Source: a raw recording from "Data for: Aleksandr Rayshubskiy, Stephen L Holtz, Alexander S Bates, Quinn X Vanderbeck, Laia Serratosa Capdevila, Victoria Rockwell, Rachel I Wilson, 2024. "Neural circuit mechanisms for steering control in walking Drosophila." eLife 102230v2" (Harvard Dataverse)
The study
The authors investigate neural circuits that control steering in walking Drosophila. This part of the deposit holds 177 two-photon trials of the central complex from four experimental and four control flies; walking and electrophysiology data also exist but are not shown.

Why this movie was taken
It is one routine trial (experimental fly 19, trial 29), not chosen for its content, from a set apparently made to perturb the compass network. Inferred from labels: GCaMP6f (brighter when calcium rises) in E-PG compass neurons, and the ATP-gated channel P2X2 in P-EN1 neurons, to be activated by pump puffs (presumably ATP); controls lack the P-EN1 driver. The fly is probably tethered on a ball. Top: green, inferred GCaMP6f; magenta, red detector, source unknown. Bottom: green dF/F of the same field, black-red-yellow-white for 0 to 2.0, baseline each pixel's 20th percentile. 250 frames, 0.2421 s each, 0 to 60.5 s. Inferred puffs at 4.4, 6.5, 7.2, 17.1 and 32.8 s; dose and site unrecorded. Each frame averages 3 volumes of 16 planes (nominal step 5 µm), so depths overlap. Smoothed, no motion correction: brain movement can alter dF/F. Neuropil unnamed; scale and orientation unknown.

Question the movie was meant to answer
Does the green signal change in level or position during the trial, and does any change relate in time to the puffs?

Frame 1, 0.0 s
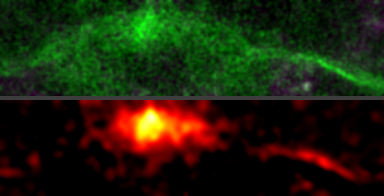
The E-PG neurons are holding a localized patch of activity before any puff, as a working compass would. In other work, E-PG cells tile the ellipsoid body and project to the protocerebral bridge and gall. Local excitation with broad inhibition keeps one "bump" of activity, whose position tracks the fly's heading. P-EN1 cells receive E-PG input in the bridge and, when the fly turns, return excitation to E-PGs shifted by one position, pushing the bump around. Here ATP should open P2X2, a cation channel, and depolarize P-EN1 cells without the fly turning. If the loop works as thought, E-PG calcium should jump or shift after a puff.

At this moment GCaMP6f is present along an arched neuropil, but calcium is concentrated near its apex, approaching the top of the dF/F scale, with a weaker shoulder toward the side where a thin neurite tract leaves. Because dF/F compares each pixel with its own low baseline, this patch is probably active E-PG neurites rather than denser labelling. The tract is modestly raised too, perhaps from calcium in E-PG fibres, though slight brain movement could do the same to so thin a structure. The first puff is 4.4 s away, so this activity is spontaneous or driven by the fly's senses and behaviour.

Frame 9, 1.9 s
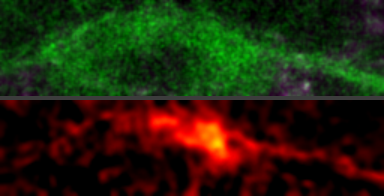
The E-PG bump has moved along the arch with no puff to drive it, so the compass is updating by itself. Calcium stayed highest at the apex through about 1.0 s, fluctuating in strength, then fell sharply by 1.2 s to leave a weak, broad band. By 1.7 to 1.9 s the maximum had rebuilt on the shoulder nearer the exiting tract, less intense than the original peak, with a remnant toward the apex.

The arch outline and a nearby bright speck stay nearly in place, so brain movement alone is unlikely to explain the transfer. One group of E-PGs probably fell quiet as its neighbours were recruited, as expected if the fly turned and its own P-EN cells pushed the bump, or if visual input reset it; behaviour is not shown. The low, broad stage fits either a slide or a handover between sites, blurred by GCaMP6f decay. Later shifts after puffs must therefore be judged against this spontaneous mobility.

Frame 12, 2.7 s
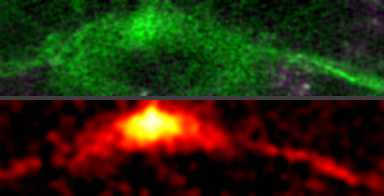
The E-PG bump has returned to the apex, reversing its earlier move, still before any puff. E-PG calcium on the tract-side shoulder held through 2.2 s while a weak remnant persisted at the apex. By 2.4 s the apex had overtaken it, and by 2.7 s it was near the top of the dF/F scale, with the shoulder reduced to a dim flank.

The apex grew as the shoulder faded, with no clear peak travelling between them, so this return looks more like a handover than a smooth slide, though a fast sweep could be hidden by sampling and GCaMP6f kinetics. Probably recurrent excitation amplified the apex group while shared inhibition suppressed its rival, as in other ring-attractor work. A turn back or visual input may have tipped the balance.

The exiting tract also looks thinner and sharper, which may partly be slight brain movement, but that would not readily explain opposite changes within the arch.

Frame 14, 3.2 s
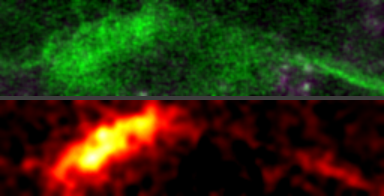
The E-PG bump is moving on from the apex down the limb away from the prominent tract, still without a puff. This continues the direction of its last move, as it might if the fly kept turning one way. At 2.9 s the apex E-PGs were still strongest, but calcium was already rising in patches along this limb. By 3.2 s one continuous active band joins apex to limb, with its strongest part well down the limb and the apex weaker.

This advance through adjoining positions fits a slide better than the handover I favoured at 2.7 s. P-EN cells probably excited the next E-PGs along while the apex group was still active or its GCaMP6f signal was decaying. Averaging three volumes could also stretch a fast-moving bump into a band.

The opposite shoulder has fallen to near baseline, consistent with shared inhibition keeping a single bump. The bright speck below the arch barely moves, so brain motion is an unlikely cause.

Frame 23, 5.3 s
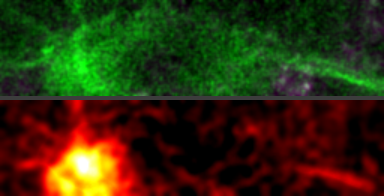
The E-PG bump has settled into the limb away from the prominent tract, and the first puff has not clearly displaced it. Limb E-PGs strengthened through 3.9 s as the apex weakened. By 4.4 s the bump was compact in the limb and the apex nearly quiet, so most of this slide came before ATP could act.

After the puff, calcium in the same group grew and spread over a larger patch through 4.9 s, then by 5.3 s fell, with the remaining activity centred slightly farther down the limb. P-EN1 depolarization could have added excitation locally, but the rise had already begun, and P2X2 effects may be delayed. The peak exceeded the display range, and the patch meets the field edge, so some of the fall may be the bump leaving view.

A thin process above the limb also becomes visible around the puff, perhaps a fibre of the active E-PGs. The speck below the arch fades at 4.6 s, so slight brain movement could contribute.

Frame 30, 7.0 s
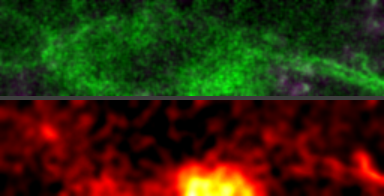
The E-PG bump has relocated to the opposite, tract-side limb just after the second puff, the clearest candidate so far for a P2X2-driven shift. Before it, the original limb's E-PGs dimmed through 5.8 s and recovered in place by 6.3 s, so the earlier fall was probably a change in strength, not departure from view. They peaked at 6.6 s, just after the 6.5 s puff. By 6.8 s they had collapsed while a new patch rose at the field's lower edge, and by 7.0 s it held nearly all the activity.

The apex stayed quiet, so the bump did not retrace its path. P-EN1 depolarization may have seeded a new group while shared inhibition silenced the old. Alternatively, the bump swept around an unseen lower part of the ring, perhaps in a natural turn.

A branch beside the tract appears as the first limb's processes fade, perhaps fibres of the newly active E-PGs. The timing is suggestive, but one trial cannot exclude coincidence.

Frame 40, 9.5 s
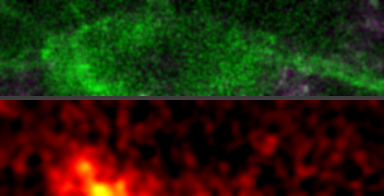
The E-PG bump has returned to the limb it occupied before its jump, after about 1.5 s on the tract side. E-PGs on the tract side first strengthened, exceeding the display range from 7.5 to 8.3 s. The third puff at 7.2 s did not send them elsewhere, but by 7.5 s their activity had suddenly spread along the lower edge toward the old limb, so extra P-EN1 drive may have recruited neighbouring E-PGs. By 8.7 s the tract side had fallen sharply while calcium reappeared low in the original limb, and by 9.5 s this limb held the only clear patch, weaker than before and extending upward.

At 8.7 s a low band links both groups while the apex stays quiet, so the bump probably swept back around the lower ring, though a handover with GCaMP6f decay would look similar.

In other work, flies turn back when their heading signal is rotated by jumping a visual cue [PMC10881393]. Such a turn, or visual re-anchoring, could explain this return. The tract and branch rise and fade with the tract-side group, supporting the idea that they are its fibres.

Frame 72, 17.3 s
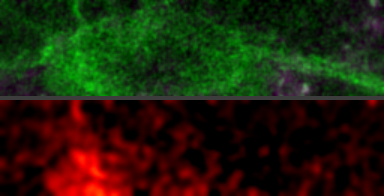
The E-PG bump stays in the limb away from the tract throughout the long gap between puffs, as expected if recurrent excitation and shared inhibition sustain a stable compass estimate. Limb E-PGs remained active near the lower field edge at 10.7 s, then surged beyond the display range from 11.4 to 12.4 s, centred slightly higher in the limb. From 13.1 to 16.0 s they held that place at moderate strength, and by 16.5 s they had strengthened again, staying strong until the fourth puff.

Amplitude thus changed far more than position. In other work, bump amplitude varies with turning speed [PMC5440168], so the surges may reflect behaviour, unseen here.

By 17.3 s, just after the 17.1 s puff, the bump has lost about half its strength within a single frame and is diffuse and slightly lower, with only a faint rise along the lower edge elsewhere. The abrupt fall suggests that P2X2-driven P-EN1 activity is starting to destabilize it, though a natural fluctuation is not excluded.

The tract also brightened modestly at 10.7 and 12.1 s while tract-side E-PGs were quiet, weakening my earlier claim that it carries only their fibres.

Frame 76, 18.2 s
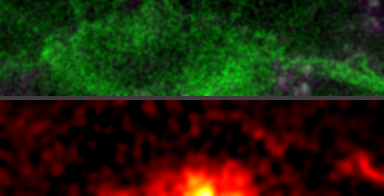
The E-PG bump has jumped to the tract side of the arch within about half a second of the fourth puff, repeating the switch that followed the second. The limb that had held it in every sampled frame since 9.5 s fell to near baseline between 17.3 and 17.5 s, as a new patch appeared low on the tract side. These E-PGs then strengthened through 18.2 s, with their maximum at the lower field edge, so the true peak may lie outside view.

A similar delay and destination after a long stable period make P-EN1 drive more likely than coincidence, though a natural turn remains possible. Probably P2X2-depolarized P-EN1 cells excited a distant E-PG group, and shared inhibition silenced the old one. The apex stayed quiet, but a sweep through the unseen lower ring could fit between frames.

The process above the old limb faded and the branch beside the tract brightened by 17.7 s, again as if different E-PG fibres were active.

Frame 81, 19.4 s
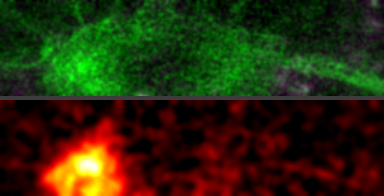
The E-PG bump has jumped back to its pre-puff limb, with no new puff, about 2 s after it was displaced. Tract-side E-PGs first strengthened and their activity shifted up the limb until 18.7 s, then dimmed at 19.0 s as calcium began rising faintly in the old limb. At 19.2 s both groups were active at similar, moderate levels, and by 19.4 s the old limb was at the top of the display range while the tract side was near baseline.

The apex stayed quiet, and the visible lower gap held only weak calcium that had been fading since 18.2 s. With no patch seen travelling between the limbs, this somewhat favours a handover over the sweep I preferred for the 9.5 s return, although frame averaging could blend two positions and the lower ring is unseen. Probably P-EN1 drive waned as ATP cleared, and visual input or a corrective turn re-excited the old group, which then suppressed its rival through shared inhibition.

The branch beside the tract faded by 18.7 s as the tract itself brightened, perhaps as the bump's shift up the limb recruited different E-PG fibres.

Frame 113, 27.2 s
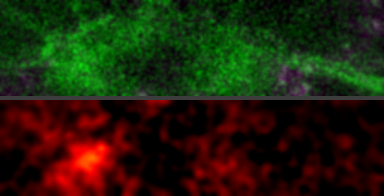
The E-PG bump breaks up and then re-forms in the old limb, all without a puff, so the heading it encodes can be recovered after a near collapse. The return at 19.4 s was brief: old-limb calcium had roughly halved one frame later, and at 19.9 to 20.2 s a weak tract-side patch was as strong as the old limb or stronger. By 20.7 s both were faint. The old limb was then alone, weak at 21.1 s and clearly active at 22.1 s, with a weak extension toward the apex. It stayed at moderate, fluctuating strength, dipping at 22.6 and 26.0 s, regaining strength between 26.5 and 27.0 s, and dipping again at 27.2 s. A faint tract-side patch accompanied it at 27.0 s.

The two groups therefore competed for about a second before one won, probably because neither had enough recurrent excitation for shared inhibition to silence the other. Visual input or weak residual activity may have favoured the old limb, and waning P-EN1 drive may have briefly supported its rival. The bump could also have briefly entered the unseen lower ring.

A collapse without a puff shows that dimming alone is not a sign of P-EN1 drive, and a weak relocation can also occur with no new puff.

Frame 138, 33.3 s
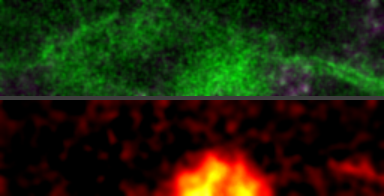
The E-PG bump has appeared low on the tract side within about half a second of the fifth puff, the same side and similar delay as after the second and fourth. The first rise is at 33.0 s, and by 33.3 s these E-PGs are strongly active.

This time the old group was already almost silent. Limb E-PGs surged at 29.2 s, were faint by 30.1 s and partly recovered. At 31.1 s, with no puff, they gave way for one frame to a moderate patch on the tract side, then regained activity at 31.3 s with an arm toward the apex, and were near baseline by 32.3 s. Only weak activity near the apex and in the old limb preceded the puff. ATP therefore need not have silenced them; P-EN1 excitation probably ignited a new bump with little competition.

The flicker at 31.1 s shows that the compass can visit this side unaided, which tempers the third match. That patch was weaker, higher in the limb and gone in a quarter of a second, whereas the bump after the puff grew quickly along the lower edge. A natural turn remains possible. A shared destination suggests the puff targets one P-EN1 group, but similar starting positions also allow a fixed-size shift.

The tract brightened slightly with each group, at 29.2 and 33.3 s, again suggesting that it carries fibres from both.

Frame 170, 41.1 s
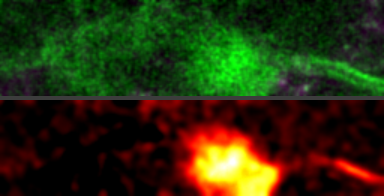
The E-PG bump now stays on the tract side for nearly 8 s after the fifth puff, unlike the returns about 2 s after the second and fourth. Its E-PGs peaked low in the limb at 33.8 s, dipped at 34.3 s, and peaked again at 35.0 s, now centred higher in the limb, where later activity remained. They then collapsed to a faint remnant at 36.7 s, regained a strong peak at 38.1 s, sank again by 39.8 s, and surged beyond the display range by 40.8 s, all without a further puff. The old limb stayed close to baseline throughout.

Recurrent excitation probably sustained the new position after P-EN1 drive faded. This weakens my 19.4 s account: waning ATP alone does not restore the old heading, so a turn or visual input probably did so earlier. Alternatively, the fly truly turned here, or ATP lingered. The climb up the limb repeats the one at 17.5 to 18.7 s, so the bump may drift away from the driven group as P-EN1 drive wanes.

Two collapses and recoveries in place suggest that bump strength can vary separately from position, perhaps with behaviour. The tract dims and brightens with the bump, as E-PG fibres should.

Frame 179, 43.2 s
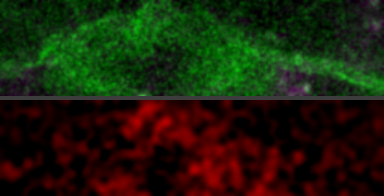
The tract-side E-PG bump collapses again without a puff, this time leaving no clear winner in view. Its E-PGs peaked at 41.3 s, beyond the display range, then weakened in place to a moderate level by 42.5 s. They held there through 42.8 s, then fell to a faint remnant by 43.2 s. That last drop, within about half a second, is fast enough that their firing probably fell sharply, with GCaMP6f decay setting much of the remaining time course. The tract's calcium signal faded with them, as expected of their fibres, while the arch stayed visible, so loss of focus is unlikely.

Weak activity now spans the apex and the tract-side limb, with a trace low in the old limb. This resembles the broad, low stage at 1.2 s, which preceded a move, but in-place collapses also re-formed. Recurrent excitation has probably fallen too low to sharpen one peak, leaving the compass more open to visual or turning input. A bump in the unseen lower ring remains possible.

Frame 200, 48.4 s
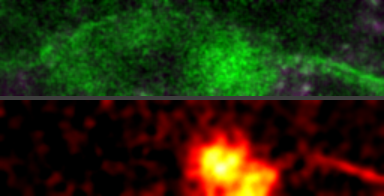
The tract-side E-PG bump rebuilds, collapses and rebuilds again in nearly the same place, all without a puff, so the low state at 43.2 s did not lead to a lasting move. These E-PGs were moderately active again by 43.5 s and slightly stronger at 44.9 s, then weak by 45.7 s. At 46.4 s weak calcium low in the old limb matched or exceeded what remained on the tract side, and by 46.7 s neither limb was more than faint. At 47.6 s calcium was still faint in both. By 48.4 s the tract-side group was near the top of the dF/F scale and the old limb was silent.

That rise within about 0.8 s fits recurrent excitation amplifying a small advantage while shared inhibition suppresses the rival. The old limb's weak return suggests that it recovers when the winner fades, but never receives enough excitation to take over. The same two lobes appear at 44.9 and 48.4 s, probably because neighbouring E-PG groups are recruited together. The tract brightens with both peaks.

Nearly 16 s after the last puff, lingering P-EN1 drive is an unlikely cause. Visual input or a weak persistent bias could restore this position; brief passage through the unseen lower ring remains possible.

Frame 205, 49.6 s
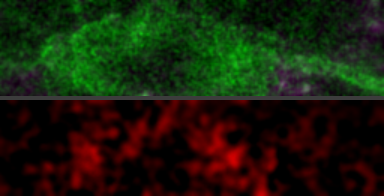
The tract-side E-PG bump collapses for a third time since 41 s, again with no puff, and leaves the compass without a clear winner in view. Its E-PGs held a strong peak through 48.8 s, with the lower lobe dimming first. They then fell smoothly to a small core by 49.3 s and a faint remnant by 49.6 s, now matched by weak activity in the old limb and traces toward the apex. Most of the loss took under a second, as expected if firing dropped sharply and GCaMP6f decay shaped the rest. The tract's calcium signal faded too, while the arch stayed visible, so loss of focus is unlikely.

The old limb rose only slightly as the bump failed, probably because shared inhibition relaxed without any group receiving enough excitation to take over. Recent peaks near 41.3, 44.9 and 48.4 s are about 3.5 s apart, perhaps reflecting bouts of movement, but three peaks cannot establish a rhythm.

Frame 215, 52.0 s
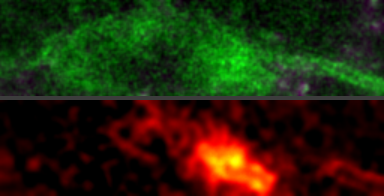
The tract-side E-PGs rebuild their bump once more without a puff, after the visible compass had almost fallen silent. A slight rise in these cells at 50.1 s did not last, and by 50.8 s they were near baseline. The only activity then was weak calcium low in the old limb and along the lower field edge between the limbs. By 51.3 s the tract-side group was moderately active, by 51.5 s its two familiar lobes were strong, and by 52.0 s they had merged into one bright patch while the old limb stayed quiet.

The low band at 50.8 s gives some support to a brief excursion through the unseen lower ring, so this may be a departure and return rather than a pure loss of strength. Alternatively, a weak persistent bias or visual input re-seeded the same group and recurrent excitation amplified it. The tract brightens again with the bump. At 19 s after the last puff, direct P-EN1 drive remains unlikely.

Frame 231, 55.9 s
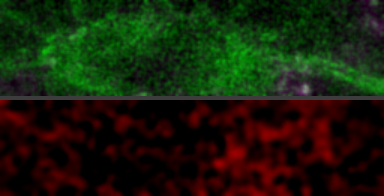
The tract-side E-PG bump keeps losing and regaining strength without a puff, while the position it encodes stays nearly fixed. Its E-PGs fell from a strong peak to weak, patchy activity by 52.7 s. At 53.0 s the remnant formed a weak band reaching up the shoulder toward the apex, then recovered to a moderate level through 53.9 s as the familiar group became strongest again, and weakened by 54.7 s. It then surged within about 0.5 s to a bright core and lower lobe at 55.2 s, and was near baseline by 55.9 s. That last loss, in about 0.7 s, suggests that firing nearly stopped and GCaMP6f decay followed.

The old limb never took over, and apart from the brief lean toward the apex the weak stages stayed with the same group. This mostly favours a change in drive over the excursion I considered at 52.0 s. Locomotor or arousal input probably scales the bump while a weak bias or visual input holds its place.

The 55.2 s peak extends the roughly 3.5 s spacing of strong peaks, making a slow rhythm more plausible, although the moderate rise between them is irregular. Residual P-EN1 drive remains unlikely.

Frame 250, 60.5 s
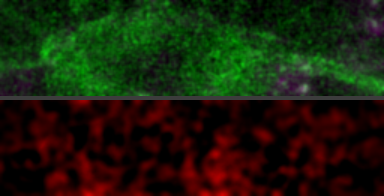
The tract-side E-PG bump returns once more without a puff, then fades, and the trial ends with no clear heading peak in view. At 56.6 s calcium was only weakly raised along the lower edge on this side. By 57.3 s the familiar group was moderately active, with the tract raised too, and it held its place at 58.3 s. It was faint by 59.0 s, and at 60.5 s weak traces low in both limbs are barely above the flicker.

The recovery again favours a remembered or visually anchored position whose strength is set separately, probably by behaviour or arousal. This weaker peak came only 2 to 3 s after the one at 55.2 s, so the 3.5 s rhythm I proposed now looks less likely than irregular bouts.

Across the trial, the bump appeared on the tract side soon after three of five puffs. That fits P-EN1 drive, but spontaneous moves mean controls must decide.

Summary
E-PG neurons form the fly's compass. In other work, local excitation and broad inhibition keep one activity bump, which P-EN cells shift as the fly turns [PMC5440168, PMC9477501]. GCaMP6f showed such a bump moving between the apex and tract-side shoulder at 0 to 2.7 s, then sliding into the opposite limb by 4.4 s, all before any puff could act.

Soon after the puffs at 6.5, 17.1 and 32.8 s, E-PG activity appeared low on the tract side (6.8, 17.5 and 33.0 s) and then spread up that limb. The first two displacements reversed within about 2 s (by 8.7 to 9.5 s and at 19.4 s), the second only after weak competition between the limbs until about 21 s. After the third, every later strong peak was on the tract side.

Bump strength also varied without puffs. It repeatedly collapsed and re-formed on the tract side between 36.7 and 58.3 s, ending with no clear peak at 60.5 s. Probably recurrent excitation and shared inhibition select the position, while behavioural state scales activity.

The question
Yes, E-PG calcium changes in both level and position, and the position changes are related in time to the puffs. Three of five puffs were followed within about half a second by a strong bump low on the tract side. The 17.1 s case is the most persuasive, because the bump had stayed in one limb since 9.5 s and was strong until the puff. However, the 4.4 s puff did not clearly displace it, and the 7.2 s puff found it already tract-side and only widened it. Brief, weaker tract-side patches also appeared without a new puff, at 20.2 and 31.1 s.

Other trials support P-EN1 causation. In another trial of this fly all six puffs were followed by the same low tract-side activity, and a second experimental fly also shifted consistently. In two control trials without the P-EN1 driver, 18 puffs produced no shift beyond the bump's ordinary movement, although much of those rings was out of view. Pooled controls are still needed. Level changes show no consistent relation to puffs in this trial.

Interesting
1. E-PG strength collapses while position is recovered (36.7 to 38.1, 39.8 to 40.8, 55.9 to 57.3 s). A gain signal separate from heading memory could explain this. I am confident of the recoveries, but not of the cause, since the lower ring is partly unseen and the old limb was weakly active during another low stage at 46.4 s. Image the whole ring with ball tracking, in darkness and with a visual cue.

2. Displacement lasted about 2 s twice, but after the fifth puff the tract-side position persisted to about 58 s. The old group was nearly silent before that puff, so a weak rival may let a new heading stick. Confidence is low, from one case. Puff at measured bump strengths and track corrective turns.

3. The puff responses share a destination. P-EN1 drive might impose a fixed site or a fixed-size shift. In the other trial of this fly the bump reached the same region from the apex and from the opposite limb, which favours a fixed site, perhaps the P-EN1 cells nearest the pipette. Confidence is moderate for the site, low for the mechanism. Puff from many starting positions, recording ATP spread and faster whole-ring imaging to separate jumps from sweeps.

